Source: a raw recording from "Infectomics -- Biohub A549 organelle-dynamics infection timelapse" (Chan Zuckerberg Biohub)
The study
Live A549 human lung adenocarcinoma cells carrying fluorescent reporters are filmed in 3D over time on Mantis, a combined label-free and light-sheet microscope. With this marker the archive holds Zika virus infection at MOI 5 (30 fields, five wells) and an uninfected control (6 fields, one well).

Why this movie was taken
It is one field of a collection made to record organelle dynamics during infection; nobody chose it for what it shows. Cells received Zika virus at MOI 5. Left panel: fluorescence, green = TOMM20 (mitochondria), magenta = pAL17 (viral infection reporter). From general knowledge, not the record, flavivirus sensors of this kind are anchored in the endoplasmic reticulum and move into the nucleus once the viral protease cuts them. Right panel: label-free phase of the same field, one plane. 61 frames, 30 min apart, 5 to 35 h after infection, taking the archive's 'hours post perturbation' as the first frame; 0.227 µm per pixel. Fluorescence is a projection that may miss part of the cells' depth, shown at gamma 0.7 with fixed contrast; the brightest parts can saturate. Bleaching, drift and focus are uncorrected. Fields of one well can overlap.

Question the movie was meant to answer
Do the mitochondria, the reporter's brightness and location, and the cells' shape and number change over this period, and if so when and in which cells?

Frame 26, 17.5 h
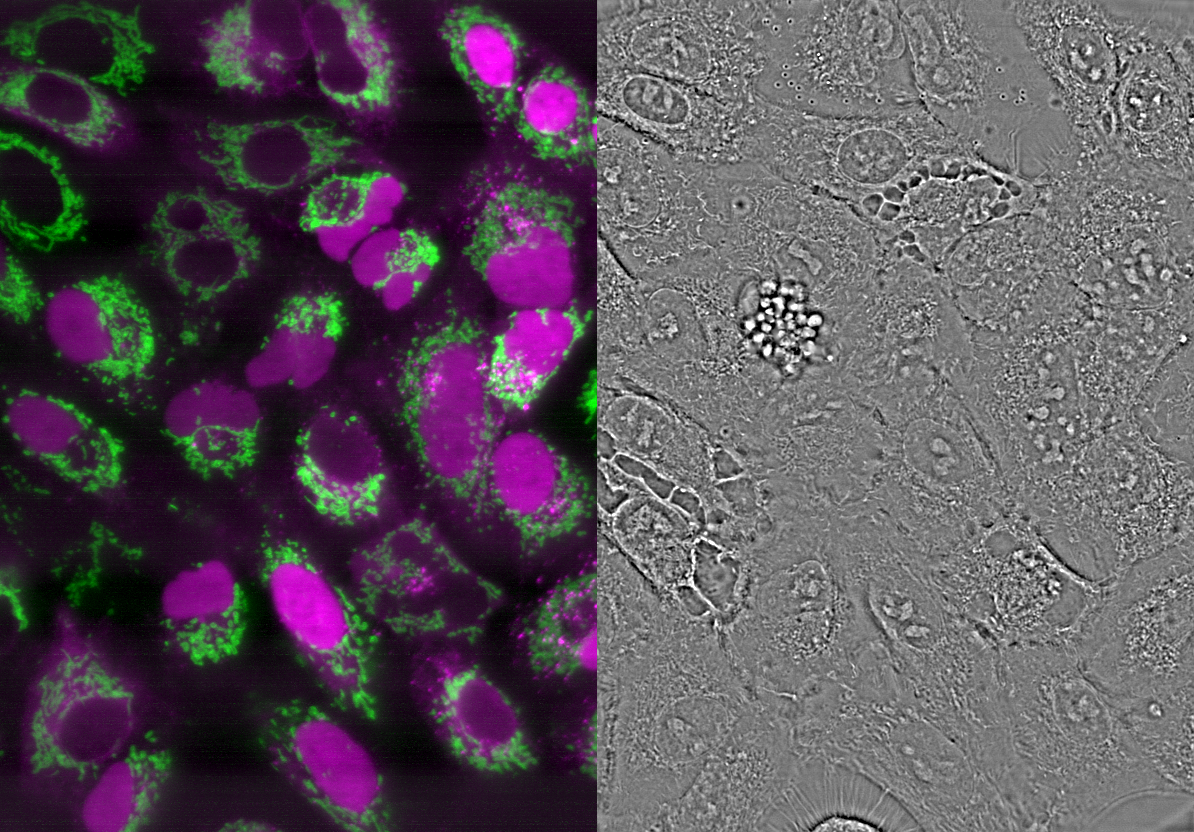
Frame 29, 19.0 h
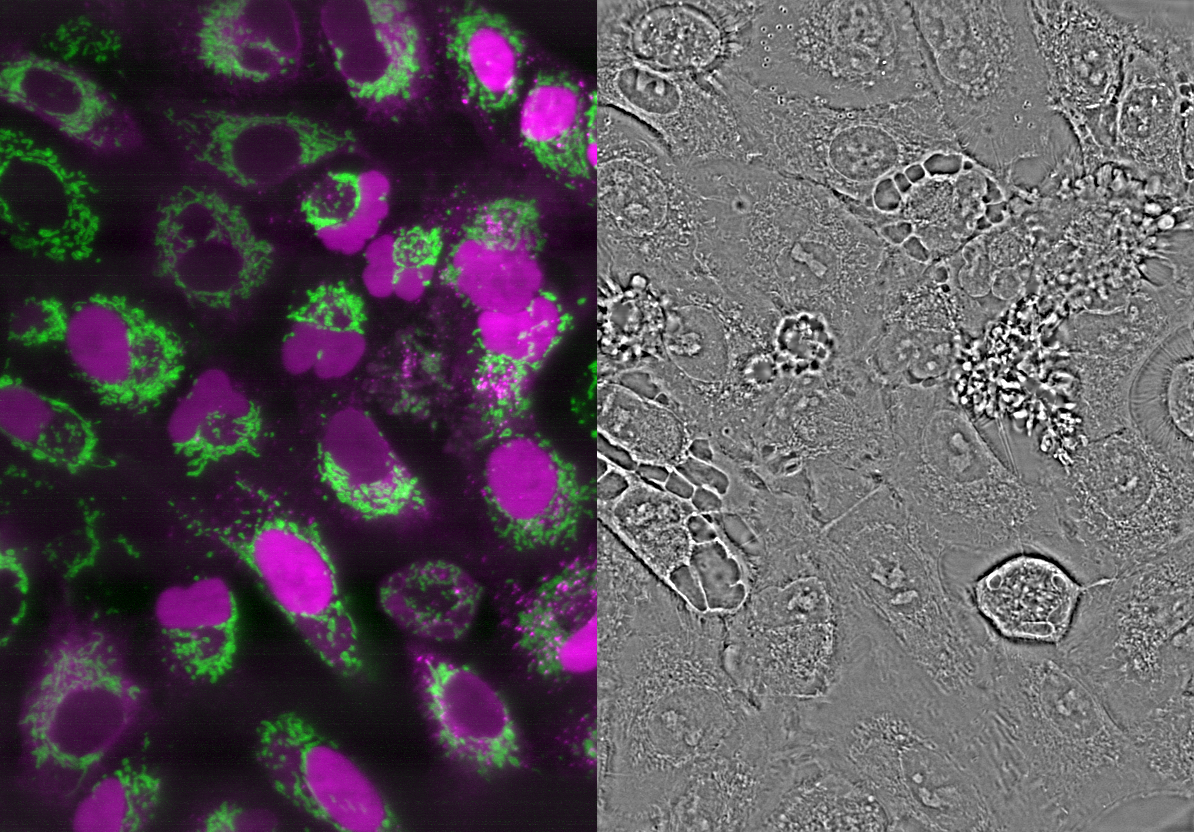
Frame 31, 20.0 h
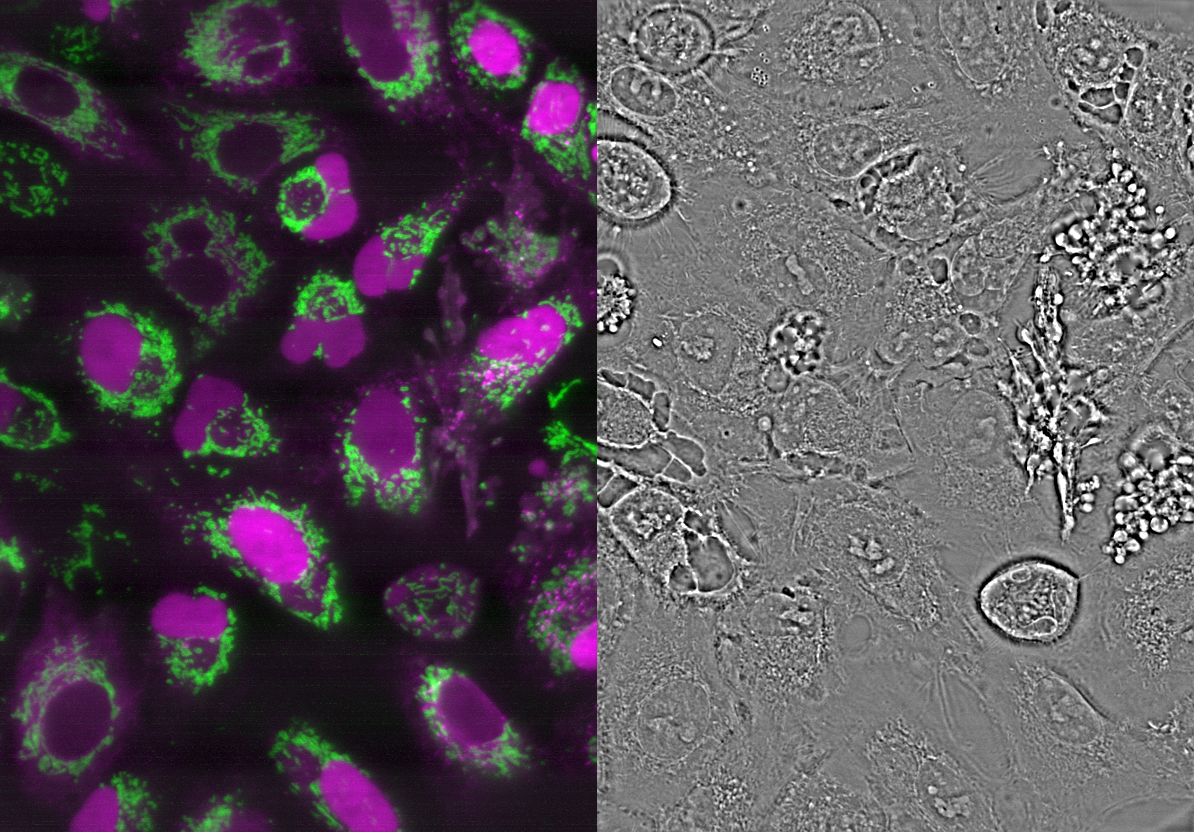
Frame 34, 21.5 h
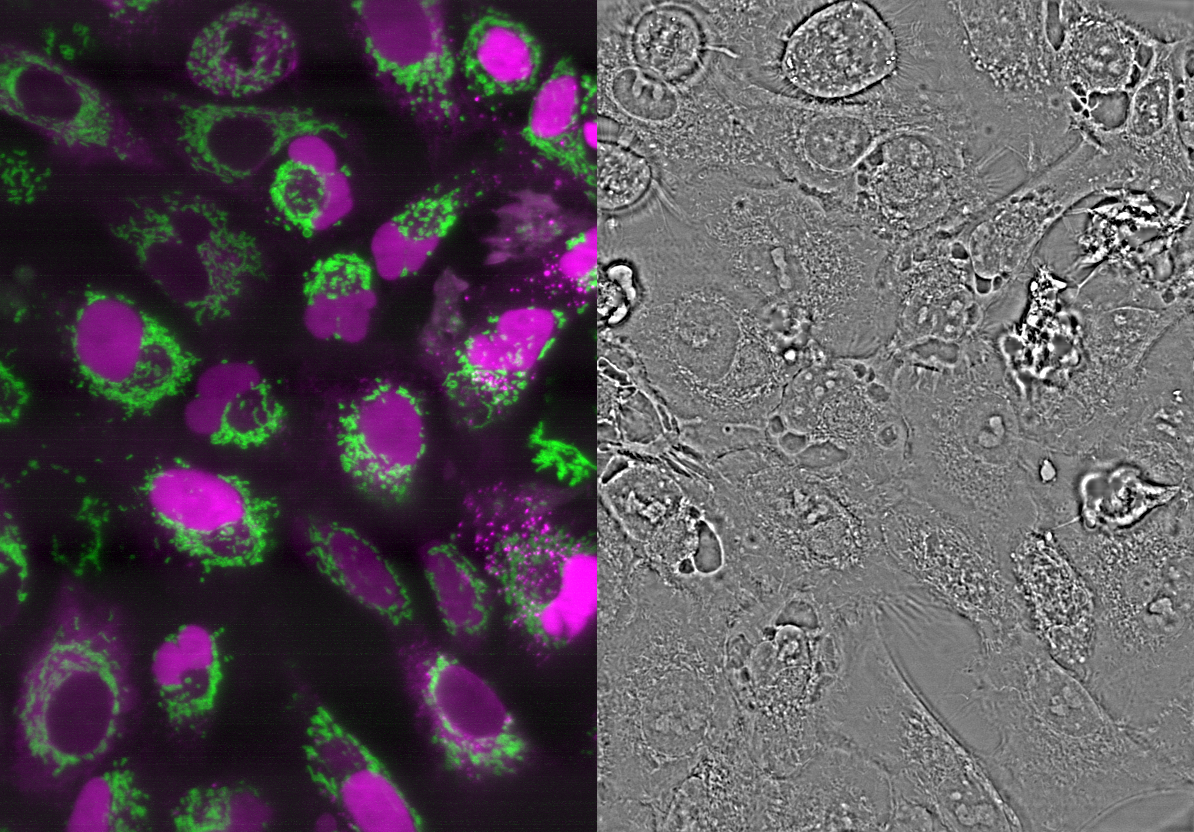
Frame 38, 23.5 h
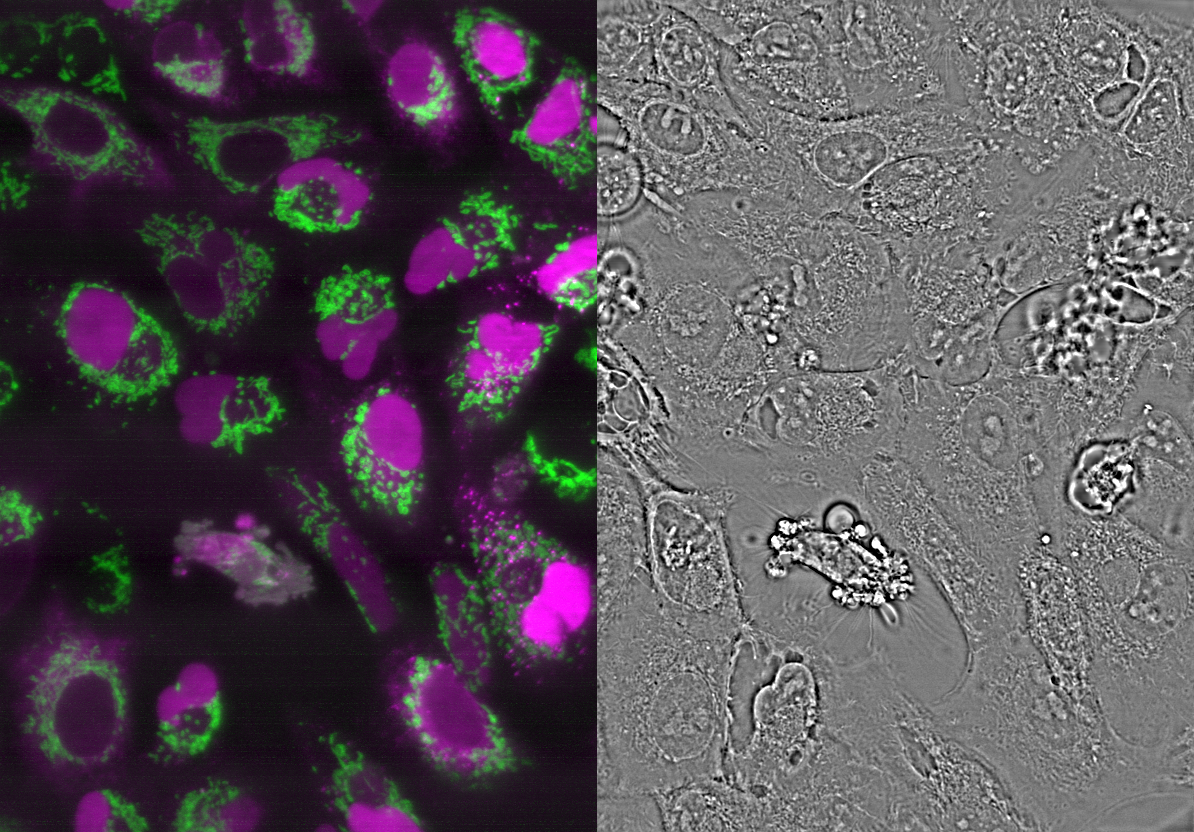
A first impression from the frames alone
Mitochondria-rimmed, reporter-poor zones appear early in recently divided cells and late in undivided early converters. Frames: zones beside lobed nuclei are first seen at 15.5-16.5 h in cells born at about 12 and 13.5 h. The lower bright cell converted by about 11 h without dividing in view and shows a zone only near 21.5 h; the bright central survivor shows one only near 30 h. Zone onset therefore does not follow the order of reporter conversion. Inference: mitotic exit may gather dispersed viral or ER material into one compact body while the nucleus re-forms around it, giving both zone and lobes. Against this, the first-division daughters showed no clear zone before dying, and the zones could be a centrosome or Golgi arrangement.

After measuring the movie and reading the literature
Early Zika factory pockets favour newly divided cells
In Zika-infected lung cells a mitochondria-rimmed pocket, probably the known viral factory, was seen by 18 hours in 5 of 14 recently divided cells and 0 of 14 undivided ones, but an automatic measure did not confirm this difference.

Zika virus rebuilds the endoplasmic reticulum into a factory beside the nucleus. The first reader saw mitochondria-rimmed, reporter-poor pockets early in daughters and late in undivided cells, and proposed that leaving mitosis gathers viral material.

First, what speaks against this. An automatic pocket measure finds no earlier onset in daughters: p=0.62 in the main movie and p=0.07 in the opposite direction over 14 daughters and 14 undivided tracks. Both first-division daughters die without a zone, while 4 of 6 undivided main-movie cells form one, two of them near 18-22 h. One undivided cell has a lobed nucleus by 13 h. No ER or viral stain exists, so the mitotic mechanism is untested.

What speaks for it. I shuffled, rotated and hid the identity of 38 cells at 17.5-18.5 h, scored them, then opened the key. Clear pockets were in 5 of 14 daughters, 0 of 14 undivided cells and 0 of 10 uninfected cells (p=0.041); with doubtful cases, 6, 1 and 0 (p=0.077). The positives come from three wells. The masking was partial, since I had seen the strips, and siblings are not independent. The metric has known faults: mitochondria over a pocket delay it (ring daughter 2, about 16 h by eye but 24 h by metric), and gaps between neighbours give false hits. So the timing association is suggestive, not established. Small daughters with crowded mitochondria also make a pocket visible sooner, and I did not match for size.

The pockets themselves are secure. They recur in 3 of 3 further infected movies. Late enclosed pockets occur in 64 of 238 high-ratio nuclear detections in infected fields, 1 of 41 high-ratio uninfected detections and 3 of all 102 uninfected ones (detections, not cells). In early frames the measure hardly separates them (14/143 v 5/79). Five sampled uninfected divisions left no lasting pocket. Projection can hide or enclose a pocket and shift single onset times, but does not readily explain pockets that follow a cell for hours. The reader's point that onset does not follow conversion order is compatible with the data (rho=-0.44, p=0.27, n=8).

Identity is inferred. The nearest paper, PMC8699624, shows Zika compartments beside concave nuclei rising from 23% to 79% of infected cells between 12 and 24 h. In A549 cells replication vesicles cluster to one side between 16 and 30 h (PMC13288479), and live imaging shows ER clusters merging into one compartment (PMC10754076). The structure is therefore known. What remains new is only the possible head start after division, which I did not find in print. Division is neither required nor sufficient; whether it advances onset needs independent blind scoring of all 30 fields, matched for cell size, with an ER or dsRNA marker.

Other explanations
1. True earlier compaction after division (~30%). For: masked 5/14 v 0/14, p=0.041; 7/14 v 0-1/14 unmasked; seen in three wells. Against: metric p=0.62 main, p=0.07 reversed pooled; lenient p=0.077; daughters without zones; siblings not independent.

2. Detection bias (~45% as main cause of the difference). Daughters are small with crowded mitochondria, so a pocket is enclosed and visible sooner. Fits the strips. Needs matching on cell size; not run.

3. Ordinary centrosome/Golgi clearing (~8% as sole cause). Against: masked 0/10 uninfected; five uninfected divisions without lasting pocket. Published ZIKV compartments lie around the centrosome, so location alone cannot decide.

4. Nuclear lobes from mitosis, not from the zone (~50% for ring daughters): lobes at 12.5-13 h, before the zone. Against generality: an undivided cell is lobed by 13 h.

5. Artefact (<5% for zones): projection can hide a pocket under mitochondria or enclose a gap between neighbours, and did shift single onsets by hours. It cannot readily make pockets that follow a cell for hours and are near-absent in controls. Bleaching lowers means; thresholds are per cell. No repeated frames.

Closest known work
Nearest: PMC8699624 (opened), ZIKV in SNB19. Same: mature compartment beside the nucleus in 23% of infected cells at 12 h and 79% at 24 h, toroidal around the centrosome, nucleus concave. Mitotic infected cells were few with normal spindles; double thymidine block gave poorly organised viroplasms. Differs: fixed cells, no alignment to division.

PMC13288479 (opened), A549: ZIKV/WNV replication vesicles go from symmetric at 16 h to clustered at the MTOC by 30 h in a vimentin cage; mitochondria condense with the cluster (shown for WNV). Differs: fixed, no lineage.

PMC10754076 (opened), live ZIKV: ER clusters grow, merge and converge into a main compartment of 50-300 um2. No cell-division analysis found with my search terms.

PMC13517270 (opened): NS3 alone drives a compartment-like structure; no match for mitosis.

Abstract only: PMC9640912 (protease-cleaved reporter, DENV), PMC5180086 and PMC9093132 (ZIKV mitotic abnormalities).

Left as new: only the tentative link between recent division and early zone onset.

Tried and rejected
- My first draft rejected the division link on the metric and on cells without a match; the masked test then came out partly for the reader, so I moved to 'cannot tell'.
- Automatic pocket metric as a single clock: useful late, weak early (14/143 v 5/79) and with false hits.
- The first metric run stopped on a missing frame after the population table and four tracks; rerun with a smaller crop.
- N/C>2 conversion times before about 10 h are unreliable, as tracks can start on neighbours; N/C>1.5 also occurs in uninfected nuclei, so it is not conversion proof.
- Solidity as lobe score: low solidity equally common in uninfected segmentations.
- Not run: all 30 fields, an independent blind scorer, size matching, pair-level statistics; impossible here: ER/dsRNA/centrosome stain.
- Literature searches on cell-cycle phase and compartment onset found nothing direct.

